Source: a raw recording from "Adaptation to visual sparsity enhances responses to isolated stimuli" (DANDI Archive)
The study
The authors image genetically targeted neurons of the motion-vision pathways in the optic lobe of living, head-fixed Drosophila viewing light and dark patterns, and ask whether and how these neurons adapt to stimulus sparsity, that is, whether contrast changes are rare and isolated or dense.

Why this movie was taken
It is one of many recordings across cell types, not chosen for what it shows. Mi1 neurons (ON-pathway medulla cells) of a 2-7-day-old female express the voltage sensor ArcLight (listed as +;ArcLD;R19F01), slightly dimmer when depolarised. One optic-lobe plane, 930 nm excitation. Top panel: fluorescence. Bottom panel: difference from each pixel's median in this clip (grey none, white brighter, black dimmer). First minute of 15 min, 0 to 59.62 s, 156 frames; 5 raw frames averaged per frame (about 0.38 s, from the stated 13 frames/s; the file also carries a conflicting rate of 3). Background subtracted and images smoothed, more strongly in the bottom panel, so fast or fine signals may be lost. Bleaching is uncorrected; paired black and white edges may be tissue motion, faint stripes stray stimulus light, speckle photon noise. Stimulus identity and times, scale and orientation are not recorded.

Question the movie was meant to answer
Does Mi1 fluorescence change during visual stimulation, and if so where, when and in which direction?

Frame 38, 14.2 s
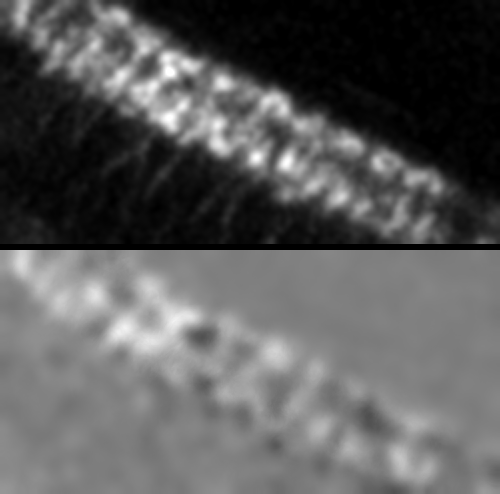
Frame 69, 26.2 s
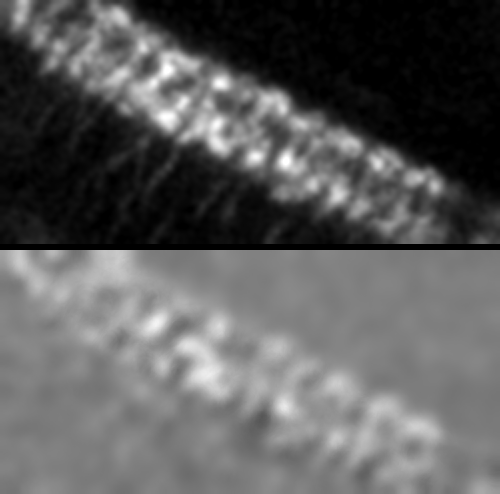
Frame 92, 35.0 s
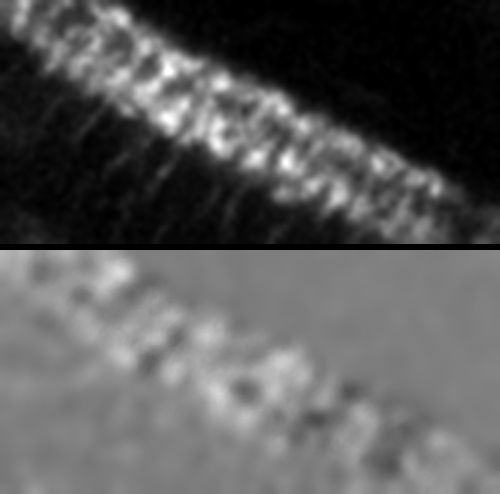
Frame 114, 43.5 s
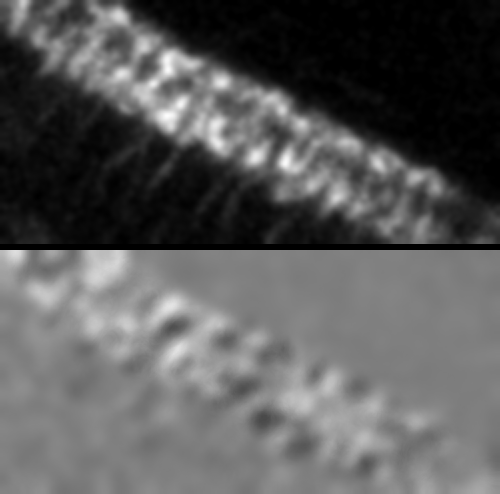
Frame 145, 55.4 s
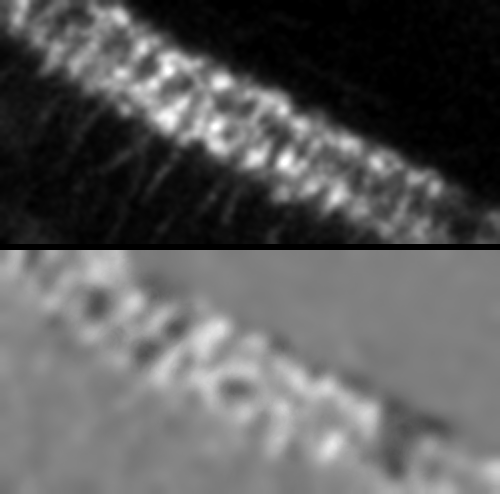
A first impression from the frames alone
Local Mi1 dimming deepens through a lit period instead of adapting. At 32.3 s arbors along most of the layer dim together as stray light rises. Most recover, but one compact block deepens to about 7% below its median by 33.8 s and is mostly back by 34.6 s, after the light falls. Texture and neurites stay sharp and there is no matching bright edge, so movement explains it poorly. Known Mi1 calcium responses peak at onset and relax to a plateau, so a deepening over about 1.5 s is unexpected, and it is probably too slow to be ArcLight kinetics alone. Inference: these columns see a later or growing local stimulus, or network input (loss of lateral inhibition, plateau-supporting inputs) builds up in them. For a study of sparsity this is the most informative event: a local sustained response on top of a shared transient.

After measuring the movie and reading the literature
Fly neurons' sustained light response varies by place
A patch of fly visual neurons that seemed to respond more and more strongly during one two-second lit period gives, on average, a flat lasting response in 12 of 13 lit periods while neurons further along fade, so the build-up was an unusually steep single trial.

First, what could not be tested: stimulus file, receptive fields, raw 13 Hz frames and a voltage-insensitive marker were unavailable, so the cause of the local pattern is untested. The test for a systematic build-up was run and came out against it in this block.

Mi1 neurons depolarise to light, and ArcLight dims when they do. The first reader saw a compact block darken more and more in one lit period. The event is real: the block falls to -7.9% at frame 89 and is back by frame 91, after shift and blur are regressed out.

It is not a one-off. Noise in dark pixels follows stray screen light and gives the timing, about 2 s lit and 2 s dim; frames 85-90 are one lit period. The block's late dimming exceeds the lower layer's by more than 2% in 12 of 13 cycles, 11 of 12 without the cycle that picked it out. The map of late dimming is stable (split-half r=0.95; 0.38 in dim periods). But the block is only the peak of a wider sustained half: against the upper zone it stands out in 4 of 12 cycles.

It does not build up on average. The mean response is flat, -6.7 to -6.6% over five lit frames, while the lower layer goes from -4.2 to -0.6%. Deepening in the other 12 cycles is +0.6% (CI -1.3 to +2.4), and no window of 20 deepens. Results against me: the reported trial has the steepest slope of 13, three cycles in a row deepen, and deepening grows with cycle number (rho=-0.60, p=0.03, post hoc). So 'deepening instead of adapting' holds for this trial, not for the block; 'a local sustained response on top of a shared transient' is supported.

All four other Mi1 movies dim in lit periods. Only rec_16123851 shows a clear local map, and there two stretches do deepen, in 12 and 11 of 13 cycles (p<0.001). Its profile also repeats in dim periods (r=0.70), which weakens the reading as purely light-driven. The other three show no deepening.

A plateau is expected: Mi1 calcium responses peak and settle to a sustained level (PMC13211874, nearest). What is left as new is the side-by-side arrangement in 2 of 5 flies. I infer that it reflects where receptive fields fall on the lit screen (50%); network differences are untested. Frame averaging, drift and the short excerpt could exaggerate the deepening, but not the light-locked local difference, which survives in plain mean fluorescence. The record does not mention this, and the paper was not reachable.

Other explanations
1. Motion or focus: about 3%. Survives regression; shifts shared along the layer; recurs in time with light.
2. Stray light, detector or background subtraction: about 5% for the local difference. Should act along the whole layer, but the far end ends at 0 to +1.7% while the block is at -6.7%. A uniform part of the global dimming is not excluded. Slow drift is present: block-minus-lower gain in dim periods falls 7.0, 2.0, 0.6% over the clip; it is handled by a baseline for each cycle.
3. True build-up by network input (loss of lateral inhibition): about 15% for this block. For: steepest slope of 13; three cycles in a row deepen; rec_16123851 deepens in two stretches, 12 of 13 and 11 of 13 cycles (max-statistic p<0.001, 6 of 20 windows). Against: mean +0.6% (CI -1.3 to +2.4); absent from the other three flies. No inhibition was manipulated.
4. Later or growing local stimulus in this cycle: about 20% as a contributor. Stimulus content unknown. Cycle residuals are shared by rec_16123824 and rec_16123766 (r=0.6) but only 0-0.3 with this fly.
5. Local wiring or adaptation differences across the eye: about 12%; untested.

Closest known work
Nearest: PMC13211874 (opened, passages): Mi1 GCaMP6f responds to full-field flashes with a transient, then a sustained plateau until light-off; C2 silencing raises the peak. Same: plateau lasting as long as the light. Differs: calcium, cells averaged. Left as new: only that plateau and transient stretches of Mi1 voltage signal lie side by side in one plane, in 2 of 5 flies.
PMC6845231 (opened, passages): Mi1 calcium ON peak and sustained component, the latter lost with picrotoxin; no spatial map.
PMC6823504 (opened, passages): ArcLight in Mi1 (R19F01), ~13 Hz, sensor 10-80 ms; stochastic full-field stimulus, no 2 s steps.
PMC10882054 (opened, passages): functional variability of Tm9 across columns; not Mi1.
PMC8371135 (opened, passages): sustained Tm9, transient Tm4.
PMC6079023 (opened, passages): Mi1 calcium with L1 optogenetics, ex vivo; not close.

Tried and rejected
Motion/focus: rejected. Uniqueness of the event: rejected. Systematic deepening of the block: not found (20 windows, max-statistic p=0.89; plain mean 0.86), while the same test finds it in rec_16123851 (p<0.001). Sharp upper border of the block: not supported (4 of 12). Neighbours' fading after frame +1 is weak on its own: +1.2%, t=1.6; most of their fall is between the onset frame and +1. A stimulus shared across flies as cause: not supported here. Background standard deviation as a light monitor was contaminated by tissue; dark-pixel high-pass noise worked. It failed in rec_16123790 and was noisy in rec_16123851, so their onsets are taken from rec_16123766 (r=0.98 with rec_16123824); main onsets were read from the main movie itself. My earlier statement that rec_16123790 has almost no stray light is withdrawn: its monitor was not reliable.
Could not be run: raw 13 Hz traces, 15 min, stimulus alignment, receptive fields, voltage-insensitive marker.
Could processing have produced it? Five-frame averaging makes onset frames partial and hides fast peaks; the median-difference display mixes in slow drift; a one-minute excerpt gives 13 full cycles. These can shape the apparent deepening, but not the light-locked local difference measured against each cycle's own baseline.

